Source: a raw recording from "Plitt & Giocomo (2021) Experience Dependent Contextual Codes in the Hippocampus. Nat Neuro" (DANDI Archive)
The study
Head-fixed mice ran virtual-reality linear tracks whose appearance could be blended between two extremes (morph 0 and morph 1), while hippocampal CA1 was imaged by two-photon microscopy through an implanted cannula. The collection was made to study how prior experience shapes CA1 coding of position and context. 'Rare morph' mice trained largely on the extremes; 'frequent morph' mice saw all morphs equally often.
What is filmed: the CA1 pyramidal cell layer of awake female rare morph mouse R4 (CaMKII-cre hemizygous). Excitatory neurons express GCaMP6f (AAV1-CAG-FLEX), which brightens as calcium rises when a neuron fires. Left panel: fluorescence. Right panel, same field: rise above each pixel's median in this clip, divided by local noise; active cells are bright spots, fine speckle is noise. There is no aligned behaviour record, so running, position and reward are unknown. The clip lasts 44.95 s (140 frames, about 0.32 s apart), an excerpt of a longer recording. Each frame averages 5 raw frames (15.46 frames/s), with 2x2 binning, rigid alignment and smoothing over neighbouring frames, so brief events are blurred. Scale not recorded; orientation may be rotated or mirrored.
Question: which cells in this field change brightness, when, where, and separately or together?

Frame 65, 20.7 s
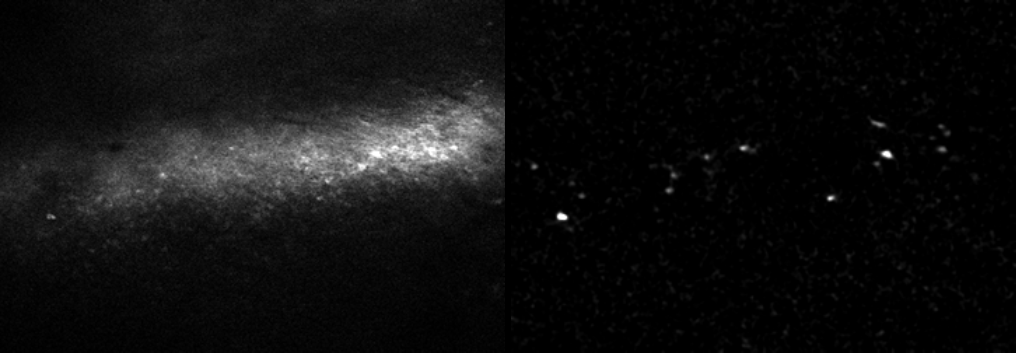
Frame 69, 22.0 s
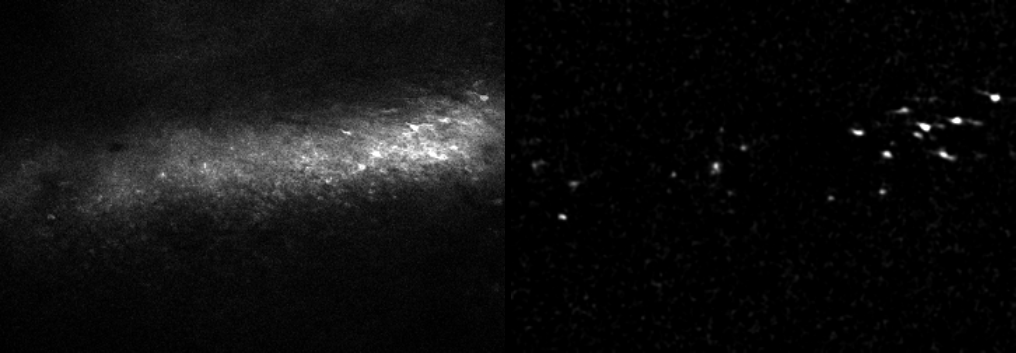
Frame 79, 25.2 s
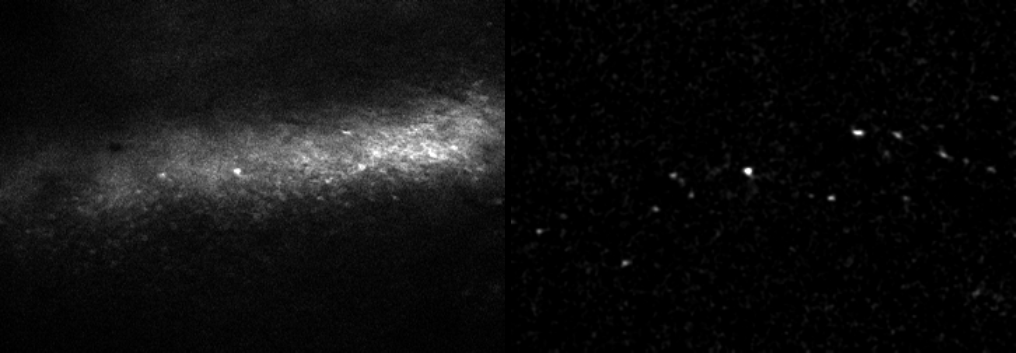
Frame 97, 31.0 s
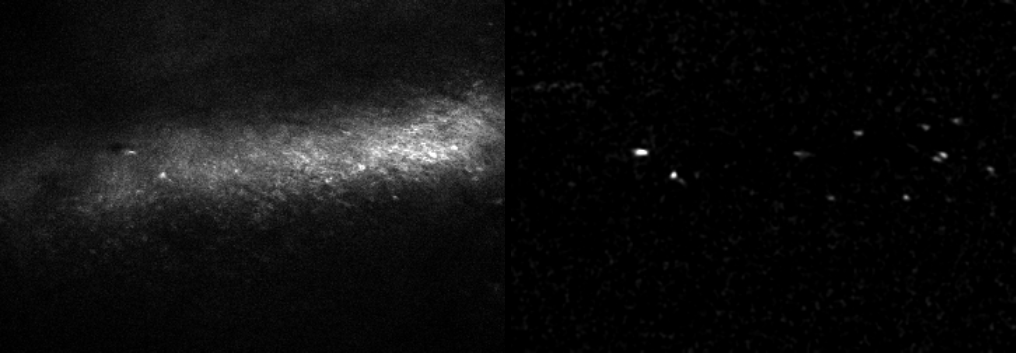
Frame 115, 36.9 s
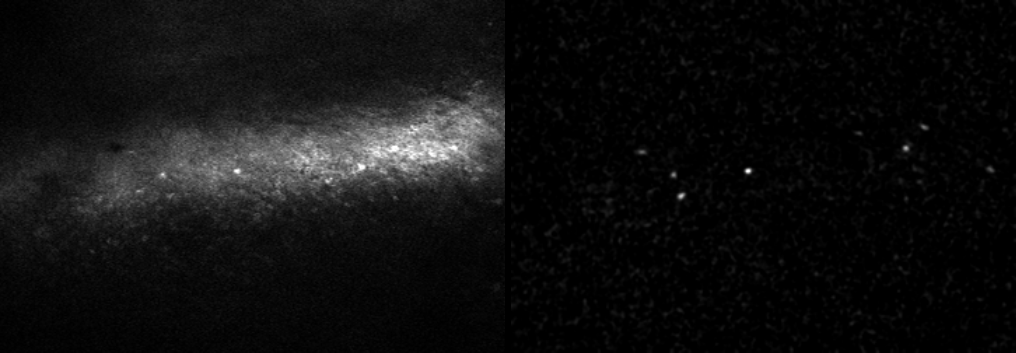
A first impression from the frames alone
Two weak sources stay raised together for about 15 s while most cells fire briefly. In the sampled frames both sources are faint by about 23 s, keep returning at fixed places (clear at 25.5, 26.8, 28.1 and 31.0 s; weaker to about 37 to 38 s) and are absent at 22.0, 39.8 and 41.1 s. A third margin source toward mid-band recurs from 20.7 to 31 s and again at 35.9 and 42.4 s. The notes do not describe them. Their course is far longer than a GCaMP6f transient. Tonic firing or raised resting calcium during a slow network state is one reading. A slow focal drift that brought bright-baseline somata into the plane is at least as likely, and would also bear on the fall in lit sources between 30 and 40 s. Both readings are inference.

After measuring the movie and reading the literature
Two hippocampal cells stay bright about 15 seconds
In one awake mouse, two of 146 light sources in the hippocampus brightened within about 1.3 seconds of each other and stayed above their earlier level for about 15 seconds while most sources lit for a few seconds; calcium activity is more likely than a focus shift, but no test here excludes the latter.

The limits come first. This is one 45 s clip without behaviour, depth reference or full-rate traces, and the available depth test is weak: replacing 30% of the image by one from another session hardly changes the landmark match (0.966 to 0.961).

What is seen. In this CA1 field, 2 of 146 active sources, one on the lower margin of the cell layer (A) and one near the bright edge (B), rise to half-plateau at 23.0 and 21.7 s. Both stay above baseline in 46 of 46 frames from 73 to 118. The median longest stay among sources is 2.9 s. The length depends on the cut-off: A and B pass 15 s at 30 and 40% of range, but only B does at 50%. A third cell, I, joins them at 40%. The first reader's 'weak' and 'absent' are display effects: median subtraction removes 53 and 40% of the rise, and half the plateau remains at 39-43 s. A had also been bright at 3-6 s. The reader's third source is a chain of brief events.

What is inferred. A single transient falls in about 1.3 s, and averaging stretches it only to 1.6 s, so several or continuous calcium events are needed if focus is steady. Calcium activity is favoured at about 70%. The change is confined to compact spots, silent landmarks move by 0.6 +/- 1.9% against 57 and 32% (a partly circular comparison), and other cells that rise at the same time follow their own courses. Landmark components predict A and B no better than time-shifted copies.

Several measurements go the other way. The leading landmark component steps by the window and correlates with A and B at -0.65 and -0.78; a second also follows A's early brightness. Landmark agreement rises with both cells. Focus drift keeps about 20%.

'Together' means one shared slow step in a pair noticed by eye. Faster fluctuations are uncoupled beyond chance (r 0.20). Nothing shows a shared network state: onset counts do not switch at 20 s, and lit spots decline over the whole clip.

None of five other movies has a source raised for 15 s at any of three cut-offs. In the same mouse and field while running, both sites were quiet, but no movie with speed has a long pause.

The nearest paper opened, PMC13400744, shows a subset of CA1 place cells firing on during immobility. That would fit a pause here, which is untested. What remains is a single long plateau in two or three cells, an ordinary possibility. The source paper could not be opened.

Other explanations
1. Slow focus drift, about 20%: the landmark correlations above are for it; compactness, unlike time courses of other cells and chance-level prediction are against. Not excluded. A whole-pixel sideways shift is excluded: residual shift stays within about 0.1 px and the test does detect 1 px.
2. Raised resting calcium or an unhealthy cell without much firing, about 8%: smooth plateau for; partial dips and later fading against. The 5-frame averaging prevents a decision.
3. A specific link between A and B, about 7% (it can overlap with the main reading): one shared step in a pair chosen by eye; detrended r 0.20 is not above chance.
4. Processing artefact, under 2%. Averaging plus 1-2-1 smoothing stretches a single 1.3 s event to only 1.6 s above 40%, so it cannot make 15 s; it could merge separate events less than about a second apart, so 'continuous' is unproved. Median subtraction weakens, not creates, the rise. A and B do not clip. The excerpt cuts 45 s from about 300 s, so whether the plateau is typical of these cells is unknown.

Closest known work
Nearest opened: PMC13400744 (passages read). In head-fixed mice, CA1 place cells keep firing while the animal is still in their field (3.82 Hz against 12.90 Hz running), about 1.7-fold more after a switch to active immobility, driven by a subset. Same: a minority of CA1 cells staying active. Differs: firing rates with behaviour; here imaging without it, so rest and place are unknown. What is left as new is only a roughly 15 s plateau in 2 (perhaps 3) of 146 sources, seen once.
PMC12712063 (passages read): CA1 pyramidal cells rise together at run onset and ramp down (time constant about 3 s), with similar responses in an immobile task. Same: joint rise and gradual fall. Differs: much shorter, over many trials.
PMC7318612 (passages read): z motion of microns can imitate state modulation, chiefly in small boutons. Bears on rival 1.
PMC6428725 (abstract only): interneuron dendrites in locomotion and immobility; different cells.

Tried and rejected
- Landmark match before/during the window (0.99 of split-half reliability) is no longer used as strong evidence: its positive control showed it insensitive to small plane changes.
- Landmark agreement as a proxy for running: rho 0.63, 0.55, 0.75, but -0.23 in the same mouse.
- Fraction of active cells as a proxy for speed: rho 0.62, -0.21, 0.35, -0.05.
- Shared 3.6 s rhythm: autocorrelation 0.22-0.40 for C, E, F, only 0.08 for A; not claimed. E and F do co-vary after detrending (r 0.70), but this is outside the finding.
- New onsets per 5 s are nearly flat after the first 10 s, and do not show a switch at 20 s. This goes against a sharp network state change; noise crossings probably dominate the count.
- Lit-spot counts fall over the whole clip, so no switch time can be read from them.
- First pairing script failed and was rerun.

